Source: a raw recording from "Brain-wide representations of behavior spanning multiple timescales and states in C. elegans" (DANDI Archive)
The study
The authors image calcium in head neurons of freely crawling adult C. elegans while measuring locomotion and feeding with a separate camera. They ask how neurons across the brain represent behaviour, over which timescales, and how this depends on the animal's state.

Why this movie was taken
It is one of many recordings in the collection, not chosen for what it shows; some other animals received a heat pulse, this one no stimulus. Young adult, NeuroPAL strain SWF702, head tracked by a moving stage. Spots are neuronal nuclei, not identified. Left: GCaMP (brighter with calcium) as recorded, turning with the head. Top right: GCaMP centred and rotated to hold the head roughly still. Bottom right: calcium-insensitive red nuclear markers, aligned alike; changes shared with this panel are motion or focus. Spinning-disk volumes every 0.6 s, 100 frames, 0 to 59.55 s (volumes 475-574 of 1600). Pixels 0.36 µm. Maximum projection over depth, lightly smoothed, so depth is lost and nuclei may overlap; fast movement smears them. Alignment is rigid, so bending remains. Contrast is fixed; bleaching is uncorrected; the view may be rotated or mirrored. Separately recorded reversals (backward crawling): 14.4-19.2, 32.5-34.3 and 51.7-59.6 s.

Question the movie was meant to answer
Which nuclei, if any, change GCaMP brightness independently of the red markers, and how do any changes relate in time to the worm's behaviour?

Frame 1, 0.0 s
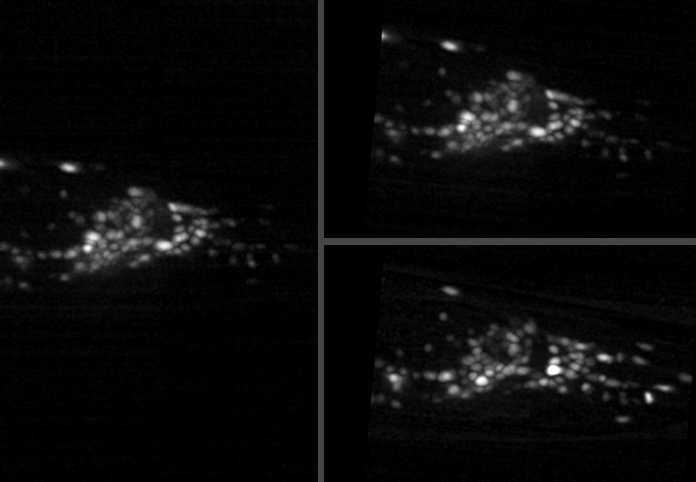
The worm's head holds most of its brain: neuronal cell bodies packed into ganglia around the pharynx, sending processes into the nerve ring, where most of their synapses form. The nose probably lies to the right, where nuclei thin out into sparse files. The dark, nucleus-poor gap is probably the nerve ring, with the anterior ganglion ahead of it and the denser lateral, dorsal and ventral ganglia behind. The row trailing backward may be the retrovesicular ganglion leading into the ventral cord.

Most worm neurons signal with graded potentials, and depolarisation opens voltage-gated calcium channels; nuclear GCaMP reports a slightly delayed, smoothed version of that calcium. In other recordings, command neurons such as AVA rise during reversals while forward-promoting neurons such as AVB and RIB fall, so the three reversals here offer natural tests.

At this moment the worm is outside any scored reversal, most likely crawling forward or pausing. GCaMP is strongest in a nucleus at the edge of the gap and in a pair within the posterior cluster, whereas the red markers peak in different nuclei. GCaMP brightness therefore does not simply follow marker level, but one frame cannot separate high calcium from strong reporter expression; only changes over time can.

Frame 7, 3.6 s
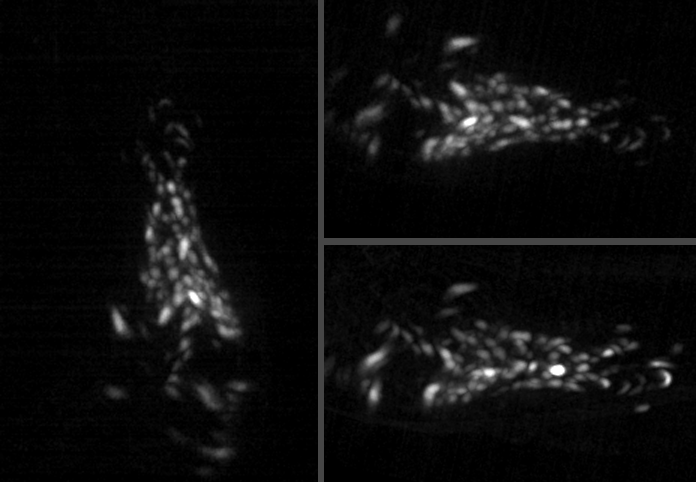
The worm swings its head through a steep bend, slowly at first and then quickly, so the nose-to-ganglia axis turns by roughly a quarter circle, with most of the turn in the last 1.2 s. The worm is crawling forward at about 0.06-0.08 mm/s, so this is steering or a deep head swing within forward movement. Head and neck muscles contracting on one side would produce it; in other recordings, head motor neurons such as SMD and RMD follow these bends, but none can be identified here.

Until about 3 s, three nuclei stay brightest in GCaMP: the one beside the gap and the former posterior pair, now separated. None of them is the brightest red nucleus, which fits sustained calcium or high reporter expression. By 3.6 s one posterior nucleus dominates and the gap nucleus looks dimmer. But both channels are stretched, the nose nuclei are smeared into arcs and the nerve-ring gap is obscured, so I would not call this a calcium change linked to the bend.

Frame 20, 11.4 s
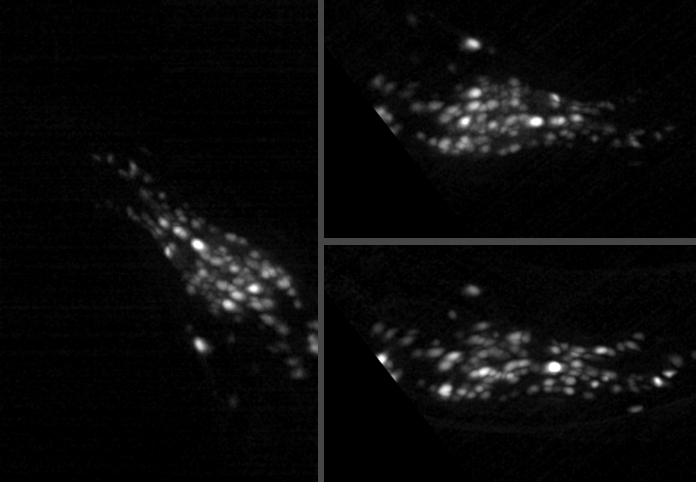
The worm sweeps its head across to one side and back in about 6.6 s: the nose swings over between 4.8 and 7.2 s, swings part way back by 9.0 s, holds almost steady, then returns by 11.4 s. It is moving forward at 0.06-0.10 mm/s, so this is the head undulation of forward crawling rather than head casting during a pause. Alternating contraction of dorsal and ventral head muscles would drive it.

The nucleus beside the nerve-ring gap is bright again by 4.8 s, so its dimness at 3.6 s was motion blur. It and the two posterior nuclei then stay prominent through both swing directions, which argues against strong modulation by head bending and fits tonic calcium or high GCaMP expression. The gap nucleus climbs slowly until it reaches the top of the display range at about 11 s, so any further rise in its calcium would now be hidden. The posterior pair looks slightly softer in the fast return swing at 11.4 s, but loses only a few per cent of its signal, so its calcium is essentially unchanged. This interval gives a baseline before the 14.4 s reversal.

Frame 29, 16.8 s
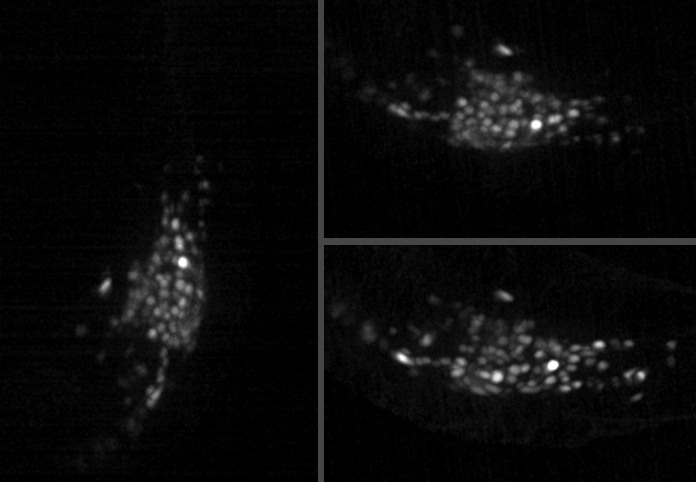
The worm slows, averaging only about 0.01 mm/s over the 3 s around the switch, and begins its first scored reversal at 14.4 s; the posterior pair of nuclei loses GCaMP signal as it does so. The inner nucleus falls first: still bright at 13.2 s, it has lost about a third of its signal by 13.8 s, one volume before the scored onset, and about half by 14.4 s. The rear-edge nucleus is unchanged at 13.8 s and then declines stepwise, reaching about half by 16.2 s. At 13.8 s the ganglia are sharp, the red marker at the inner nucleus holds steady and its GCaMP neighbours barely change, so this is a real calcium fall in one cell, followed by another. It weakens my tonic or high-expression reading for the pair. Forward-active neurons such as AVB and RIB are the expected kind of cell to fall here [PMC8570696], but these cells are unidentified; an early fall would suit a cell whose activity drops as forward drive fails.

The nucleus beside the gap stays brightest throughout, but it is already at the display ceiling, so a rise could not be seen. The head reorients quickly only after 15.0 s, once both cells are fading, and the whole head then dims slightly in both channels, far less than the pair does. Because bending or rolling may also shift nuclei in depth, recovery after 19.2 s is the key test.

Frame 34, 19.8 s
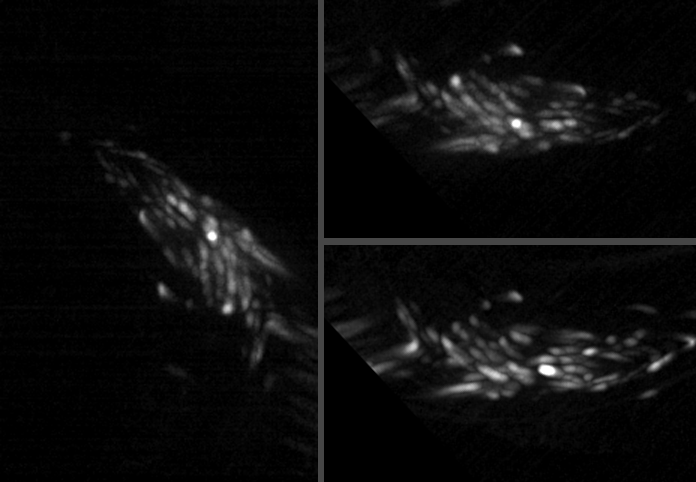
The worm finishes its first scored reversal at 19.2 s and goes straight into a sharp head turn. The head keeps nearly the same heading until 18.6 s, then turns by more than 60° in about 1.2 s, fastest at the end. One-sided head and neck contraction probably drives this, and the nose now deflects ahead of the ganglia, whereas earlier in the reversal it trailed them; the bend is again starting at the front, as in forward movement. Reversals often end in such turns, with AIB, RIB and RIV active elsewhere [PMC8570696], but those cells are not identified here.

The posterior pair has not recovered through 18.6 s, although the cluster is sharp again and the nerve-ring gap has reopened in the red markers. Sustained dimness through the reversal therefore supports a calcium fall, though a head roll could still hide nuclei. At 19.8 s one nucleus at the cluster's rear edge, in the place of the pair's rear-edge member, stands out in GCaMP without a matching red peak. Smearing dilutes a nucleus rather than brightening it, so this is probably the start of a calcium rise, within about 0.6 s of the reversal's end. The gap nucleus stays brightest from reversal into turn, but at the display ceiling, so its dependence on crawling direction cannot be judged here.

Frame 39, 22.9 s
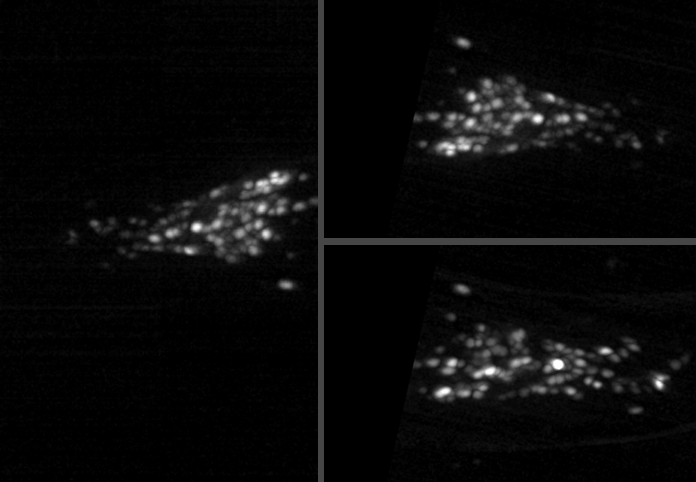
The worm completes its post-reversal reorientation and resumes forward crawling: the head axis swings about another 45° by 21.1 s and then drifts only slightly, while recorded speed climbs back to about 0.06 mm/s. One-sided head and neck contraction has eased.

The two members of the posterior pair recover at different rates. The rear-edge nucleus is back to nearly its pre-reversal level by 20.5 s, within about 1.3 s of the reversal's end, and holds there through 22.9 s without an equally prominent red match. The inner nucleus is still dim at 21.1 s but climbs in each volume, and by 22.9 s has regained about four-fifths of its earlier signal. Its calcium therefore returns more slowly, alongside renewed forward movement, whereas the rear-edge cell rises during the turn itself.

The gap nucleus, at the display ceiling through the reversal, drops below it from 22.3 s while the brightest red nucleus stays bright, so its calcium is beginning to fall. The bright row along the lower edge of the aligned head is bright in red too, so it is not evidence of activation.

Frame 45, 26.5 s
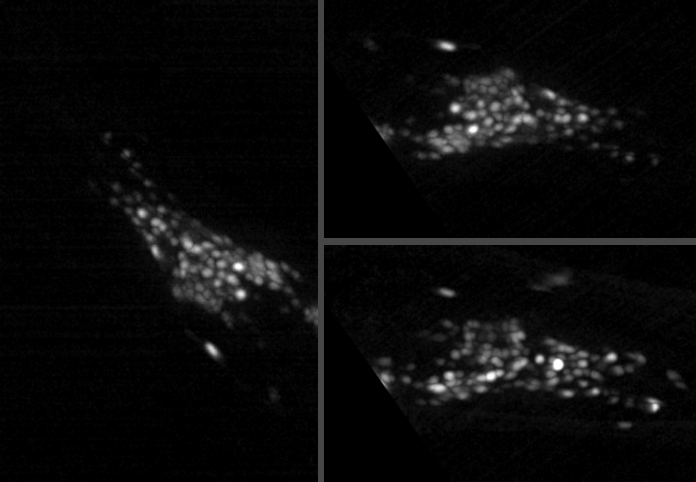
The worm crawls forward and makes another head swing: the nose barely changes heading until about 24.7 s, then sweeps across by roughly 55° through 26.5 s, fastest at the end. One-sided head muscle contraction during forward undulation probably drives it.

Two posterior nuclei again dominate the GCaMP signal, with no matching pair of peaks in the red markers. The inner nucleus completes its climb, standing out by 23.5 s and reaching its former level by about 24.1 s, 5 s after the reversal ended. The rear-edge nucleus, already recovered, stays at the level it has held since 20.5 s. Both can be followed volume by volume from the end of the turn, so they are very probably the original pair: calcium falls in both during the reversal, then returns quickly in one and slowly in the other, as expected of cells linked to forward crawling but not of a single shared signal.

The gap nucleus continues to fade, losing about a third of its signal between 21.7 and 25.3 s, and no longer stands out, while the brightest red nucleus persists. It can still be seen in the reopened gap at 25.3 s, so this is a calcium decline rather than crowding.

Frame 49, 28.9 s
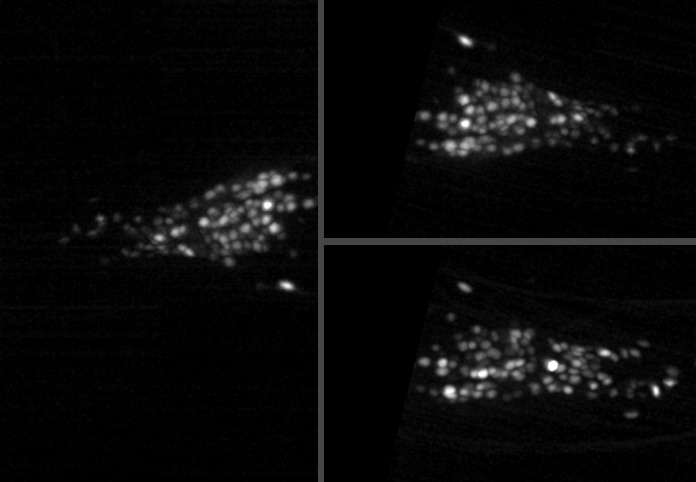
The worm swings its head back the other way, reversing the sweep seen up to 26.5 s. The head axis turns little until 27.1 s, then by about 50° by 28.9 s, mostly in the last 1.2 s. The worm is moving forward at about 0.08 mm/s, so alternating contraction of dorsal and ventral head muscles during forward undulation is the likely driver.

Both posterior GCaMP nuclei remain distinct through this opposite bend, and the red markers show no matching pair of peaks. Each varies by no more than about 10%, so the pair's recovery does not depend on one bend direction, which favours slow, locomotion-state-related calcium over a head-swing signal.

The gap nucleus stands out modestly on the rear border of the reopened nerve ring from 27.1 s. It holds at about two-thirds of its level before 22 s, whichever way the head bends and with its red signal steady. Its calcium has therefore settled at a lower level for several seconds while the worm crawls forward and both posterior cells are active. The reversal at 32.5 s will test all three again.

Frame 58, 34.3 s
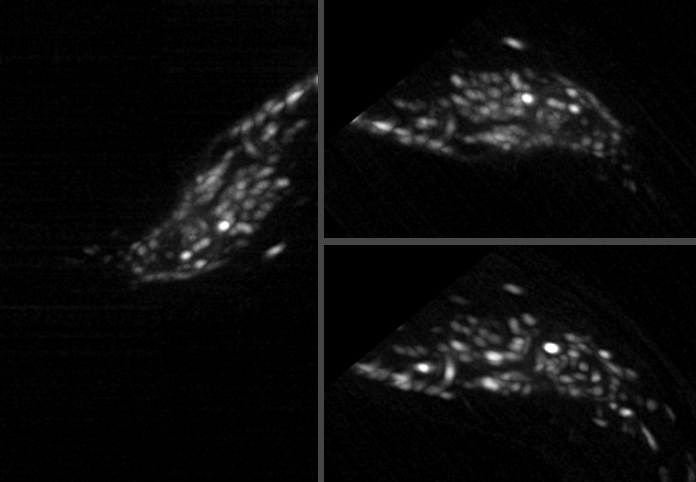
The worm slows and enters its second scored reversal at 32.5 s, and the GCaMP pattern shifts again: the posterior pair loses prominence while the gap nucleus becomes dominant. The pair's inner nucleus is brightest through 31.3 s and slightly weaker at 31.9 s; its rear-edge partner holds at its moderate recovered level. Movement smears the cluster at 32.5 s, so the switch itself is unreadable, but at 33.1 s, with much of the cluster sharp, neither stands out, nor at 33.7-34.3 s. This repeats the fall at the first reversal and fits forward-linked cells, although the posterior cells are compressed by the bend and could be hidden.

The gap nucleus, modest at 31.3 s, is a little brighter at 31.9 s, about a third brighter by 33.1 s, and back near the display ceiling by 34.3 s. It keeps its place just behind the brightest red nucleus while its own red signal stays low and steady, so its calcium rose around reversal onset. It may be reversal-linked, as AVA is in other recordings. Yet it was also bright before the first reversal, so it cannot report reversal alone. Meanwhile the ganglia swing while the nose stays curled toward the old side, so the bend reaches the nose last, as expected when waves run from tail to head.

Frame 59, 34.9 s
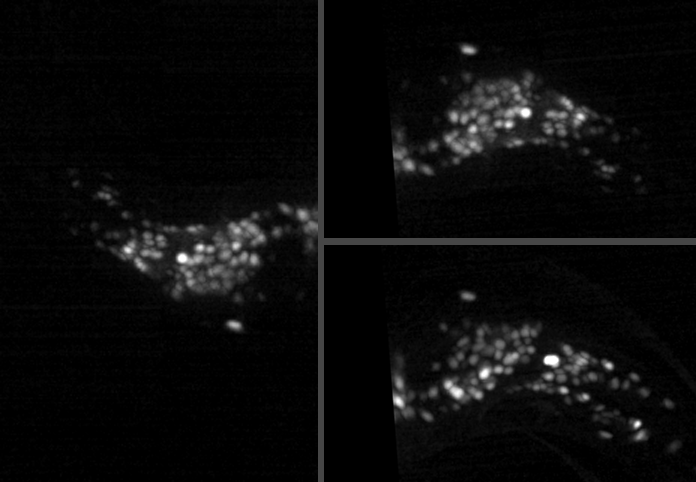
The worm leaves its second reversal, scored as ending at 34.3 s, by turning its head sharply. The head axis swings roughly 50° within one volume, while the head and neck stay arched with the nose bent the same way as before. Strong one-sided head and neck contraction probably drives this, as in the turn after the first reversal. In other recordings, AIB, RIB and RIV are active in such turns [PMC8570696].

The ganglia are now sharp enough to check the previous reading. The gap nucleus remains the brightest GCaMP spot, beside but distinct from the brightest red nucleus, so smear did not create its dominance. The inner posterior nucleus can be made out again, at about 70% of its level before the reversal, so its calcium either fell only partly or is already returning; its rear-edge partner does not stand out. A nucleus just behind the gap nucleus now ranks close behind it, although its red signal is only moderate. It may be active with the turn or the reversal, but one volume cannot show a change.

The gap nucleus staying bright just after backward crawling ends could mean activity continuing into the turn, or simply slow clearance of nuclear calcium. The following seconds should separate these.

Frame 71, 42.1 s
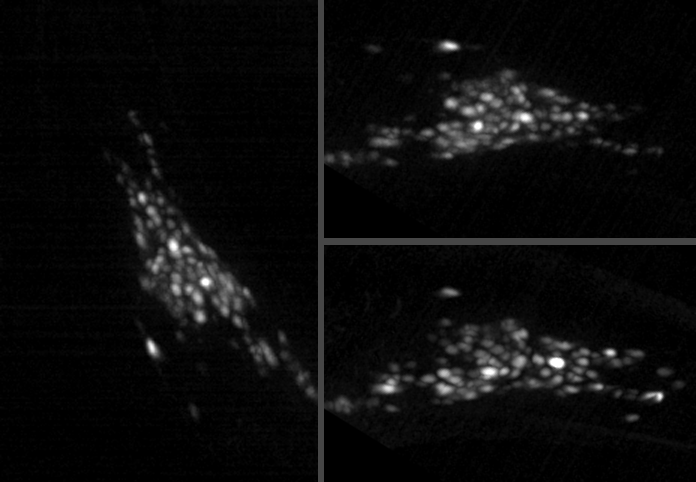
The worm leaves its post-reversal turn and resumes forward crawling while one posterior nucleus regains strong GCaMP signal. The head swings over quickly by 36.1 s, swings back gradually through 39.7 s, then returns rapidly by 42.1 s. This roughly 6 s cycle resembles the earlier one, and recorded speed recovers to 0.09 mm/s at 36-39 s, so alternating head muscles are driving forward undulation.

The recovering nucleus, the pair's inner member, is already prominent at 35.5 s, close to its former level by 36.7 s, and stays bright through both swing directions with its red signal low and steady. It is nearly restored about 1.2 s after the reversal's end, much sooner than the roughly 5 s after the first, longer reversal, supporting a forward-linked cell. The rear-edge partner remains modest, so the two need not respond together.

The nucleus just behind the gap nucleus that was bright at 34.9 s fades by about a quarter by 37.9 s while its red signal holds, and then merges with its neighbours. It probably carried a brief calcium transient around the reversal's end and turn. The gap nucleus still stands out almost 8 s after the reversal. Slow clearance alone is therefore unlikely, and the reversal link I proposed is weaker: its activity may follow another, slower variable.

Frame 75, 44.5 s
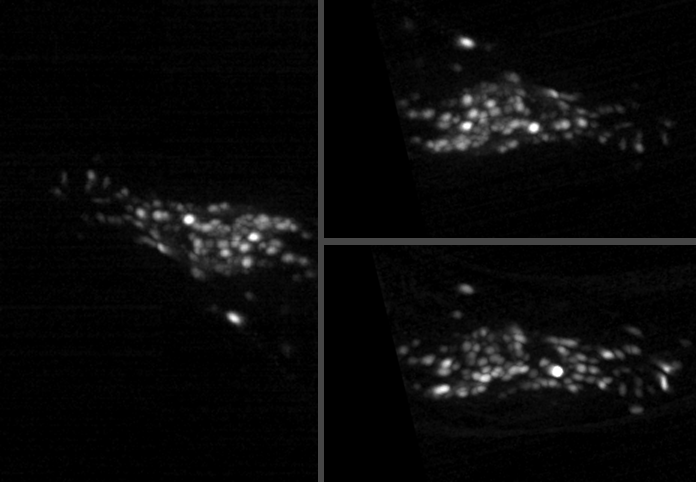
The worm continues its head undulation as it crawls forward at about 0.09 mm/s. The previous swing finishes by 42.7 s, then the head axis sweeps back by roughly 55–60° by 44.5 s, speeding up over the last two volumes. Alternating contraction of opposing head muscles probably drives this.

The gap nucleus and the inner posterior nucleus both stay bright through the change in swing direction, each varying by no more than about 5%, and the red markers show no equivalent pair of dominant peaks. Neither therefore shows clear modulation by head bending, although both are near the display ceiling, which would hide small peaks. Their shared brightness, now about 10 s after the second reversal, argues against a strict forward-versus-backward opposition between them. The gap nucleus probably follows a slower state: high reporter expression alone could not explain its dimmer period between about 23 and 31 s.

The inner nucleus's brightness just before 51.7 s will be the baseline for the third reversal.

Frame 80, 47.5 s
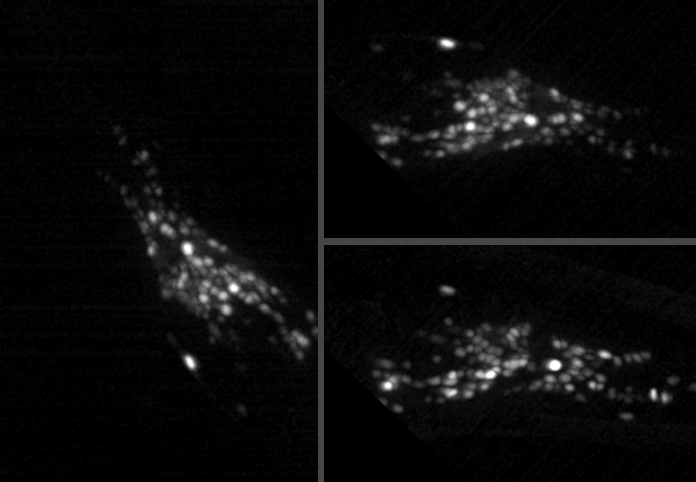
The worm completes one head swing and launches the opposite one, with the nose leading. The head axis keeps turning until 45.7 s; by 46.3–46.9 s the nose is curled the new way ahead of the ganglia, which turn by roughly 65° through 47.5 s, fastest in the last volume. A bend that starts at the nose and reaches the ganglia later fits the head-to-tail wave of forward crawling, and the worm is indeed advancing at about 0.08 mm/s, so this is not head casting in place. Alternating dorsal and ventral muscle contraction probably drives it.

The inner posterior nucleus is clearly bright at 45.1–46.3 s and still stands out at 47.5 s. The gap nucleus also stays prominent through both directions; its slight elongation late on comes with motion smear in both channels. Neither tracks the head swing. Both remain active, or strongly reporter-expressing, with the rear-edge partner still modest, about 4 s before the third reversal. A fall confined to the inner nucleus would now be informative.

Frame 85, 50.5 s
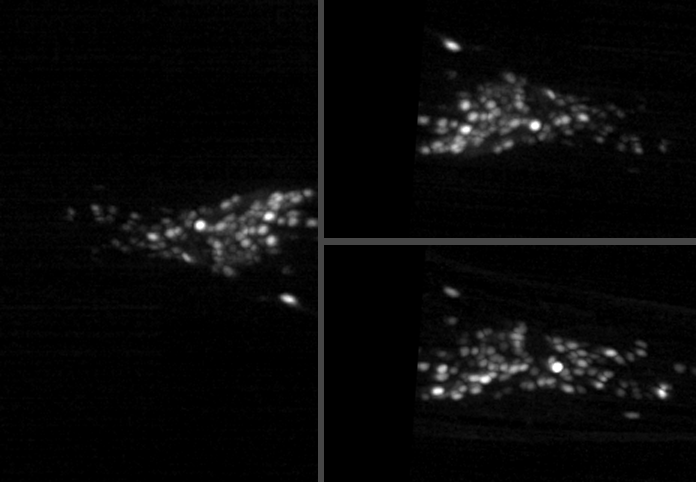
The worm swings its head back from the bend it had reached at 47.5 s. The head axis barely moves until 48.1 s, then turns by about 50° by 50.5 s, fastest in the last volume. The worm is still advancing at about 0.08 mm/s, so relaxation on one side and contraction of the opposing head muscles during forward undulation is the likely driver.

The inner posterior nucleus stays bright through 50.5 s, about 1.2 s before the third reversal, so its calcium shows no early fall. Its rear-edge partner also stands out modestly from 48.1 s, with no matching red peak, so both cells can now be tested. The gap nucleus remains the brightest in the packed ganglia, but its sharper outline reflects less smear in both channels rather than rising calcium. Its persistence about 16 s after the last reversal further favours a slow state. An isolated elongated cell outside the ganglia is also steadily bright in GCaMP, with no visible link to this swing.

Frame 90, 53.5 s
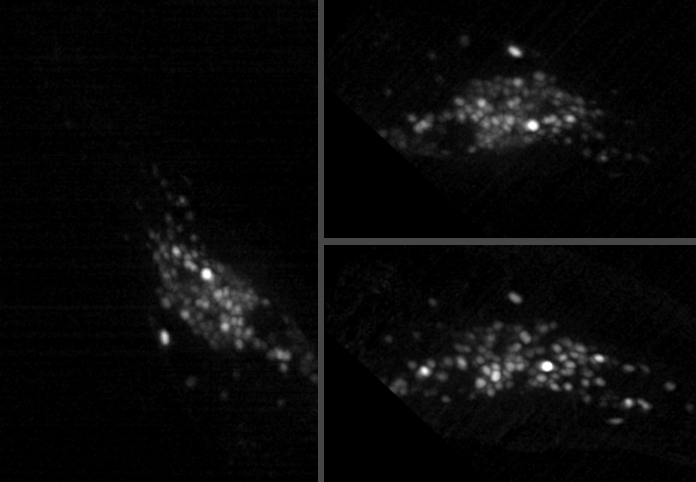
The worm enters its third scored reversal at 51.7 s, and the inner posterior nucleus again loses GCaMP signal. It still stands out at 51.7 s, has dropped by about a quarter at 52.3 s and merges into its neighbours at 52.9 s, while the cluster is smeared. By 53.5 s the nuclei are resolved again, yet only modest spots lie where the pair might be. The whole head dims by about 15% in both channels, but the inner nucleus's place dims by more than half, and bright posterior nuclei persist in the red markers. A third fall at reversal onset strengthens the case for a forward-linked calcium signal, though bending or rolling has shifted cells relative to one another, so identity is inferred.

The gap nucleus remains the brightest through the switch; it is at the display ceiling, so a rise could be hidden, and its stretching is shared with the brightest red nucleus. It does not fall with the inner nucleus.

The head axis swings by roughly 55–60° between 52.3 and 53.5 s, after reversal onset, so one-sided head and neck contraction probably accompanies early backward crawling.

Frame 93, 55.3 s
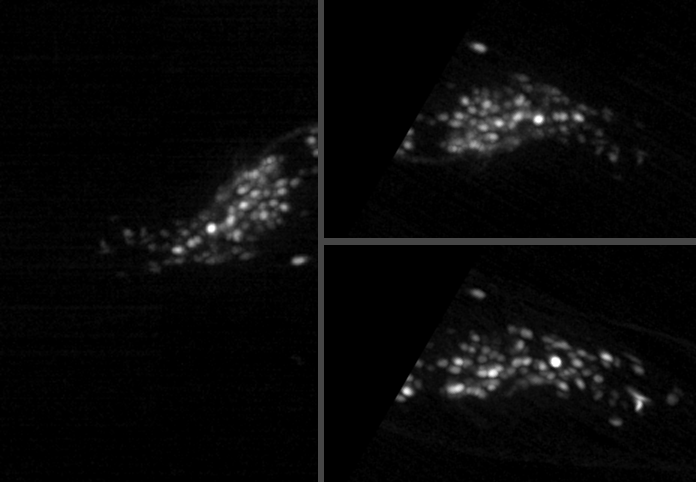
The worm continues backward crawling through its third scored reversal, and the bend now seems to reach the nose last. The ganglia begin swinging by 54.1 s and have largely turned by 54.7 s while the nose still curls toward the old side; by 55.3 s the nose has partly straightened and the head axis has turned by roughly 80°. This order is opposite to the nose-led swing at 46.3–47.5 s and fits the tail-to-head wave of backward crawling, although the nose may partly trail passively.

A different set of cells now comes on. Two nuclei in the row just behind the gap nucleus brighten from 54.1 s, gaining roughly 35–60% by 55.3 s, while their own red markers stay level or fall. Their calcium is therefore rising as the reversal continues, as expected of reversal-active neurons such as AVA, AIB and RIM elsewhere [PMC8570696], though these are unidentified. Sharper focus cannot account for it, because the red channel would have gained as well.

Farther back, the inner posterior nucleus does not regain dominance, even in the well-resolved volume at 55.3 s, 3.6 s into the reversal. The fall has outlasted the smear at onset, supporting sustained low calcium in a forward-linked cell, though the changing bend still limits identification. The gap nucleus stays brightest through the swing, again showing no clear link to bending.

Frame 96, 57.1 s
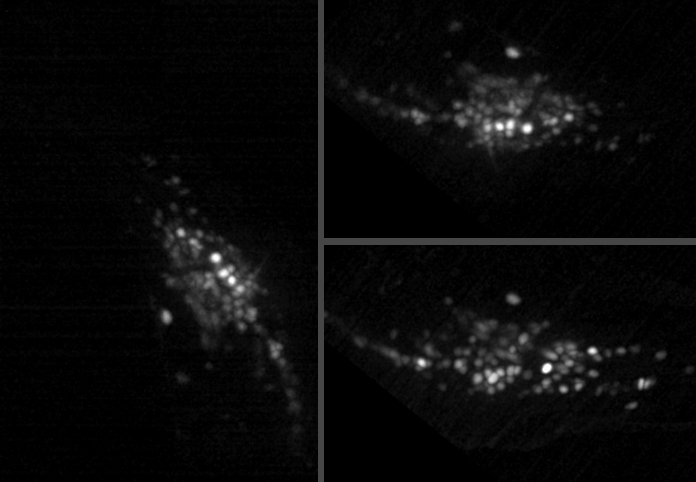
The worm keeps crawling backward at about 0.1 mm/s and makes another large head turn. The nose straightens by 55.9 s, then the head axis swings roughly 80° through 57.1 s, in the last two volumes, again with the nose trailing the ganglia. One-sided head and neck contraction during the reversal probably drives it.

The nuclei just behind the gap nucleus continue their rise. Two of them, already stronger at 55.9 s than early in the reversal, are sharp and nearly as bright as the gap nucleus by 57.1 s, and a third begins to stand out behind them. Their red markers show no comparable increase, so calcium has probably been building through this reversal rather than switching on at its start. A slow build-up over several seconds would suit neurons that help sustain a reversal or prepare the turn that ends it.

These cells are not the original posterior pair recovering: they lie at about half the pair's distance behind the brightest red nucleus and carry roughly three times the inner nucleus's red signal. Reversal-active cells such as AVA and RIM are possible, but position cannot decide. The pair's own place stays dim, and the gap nucleus stays bright through the turn, as before.

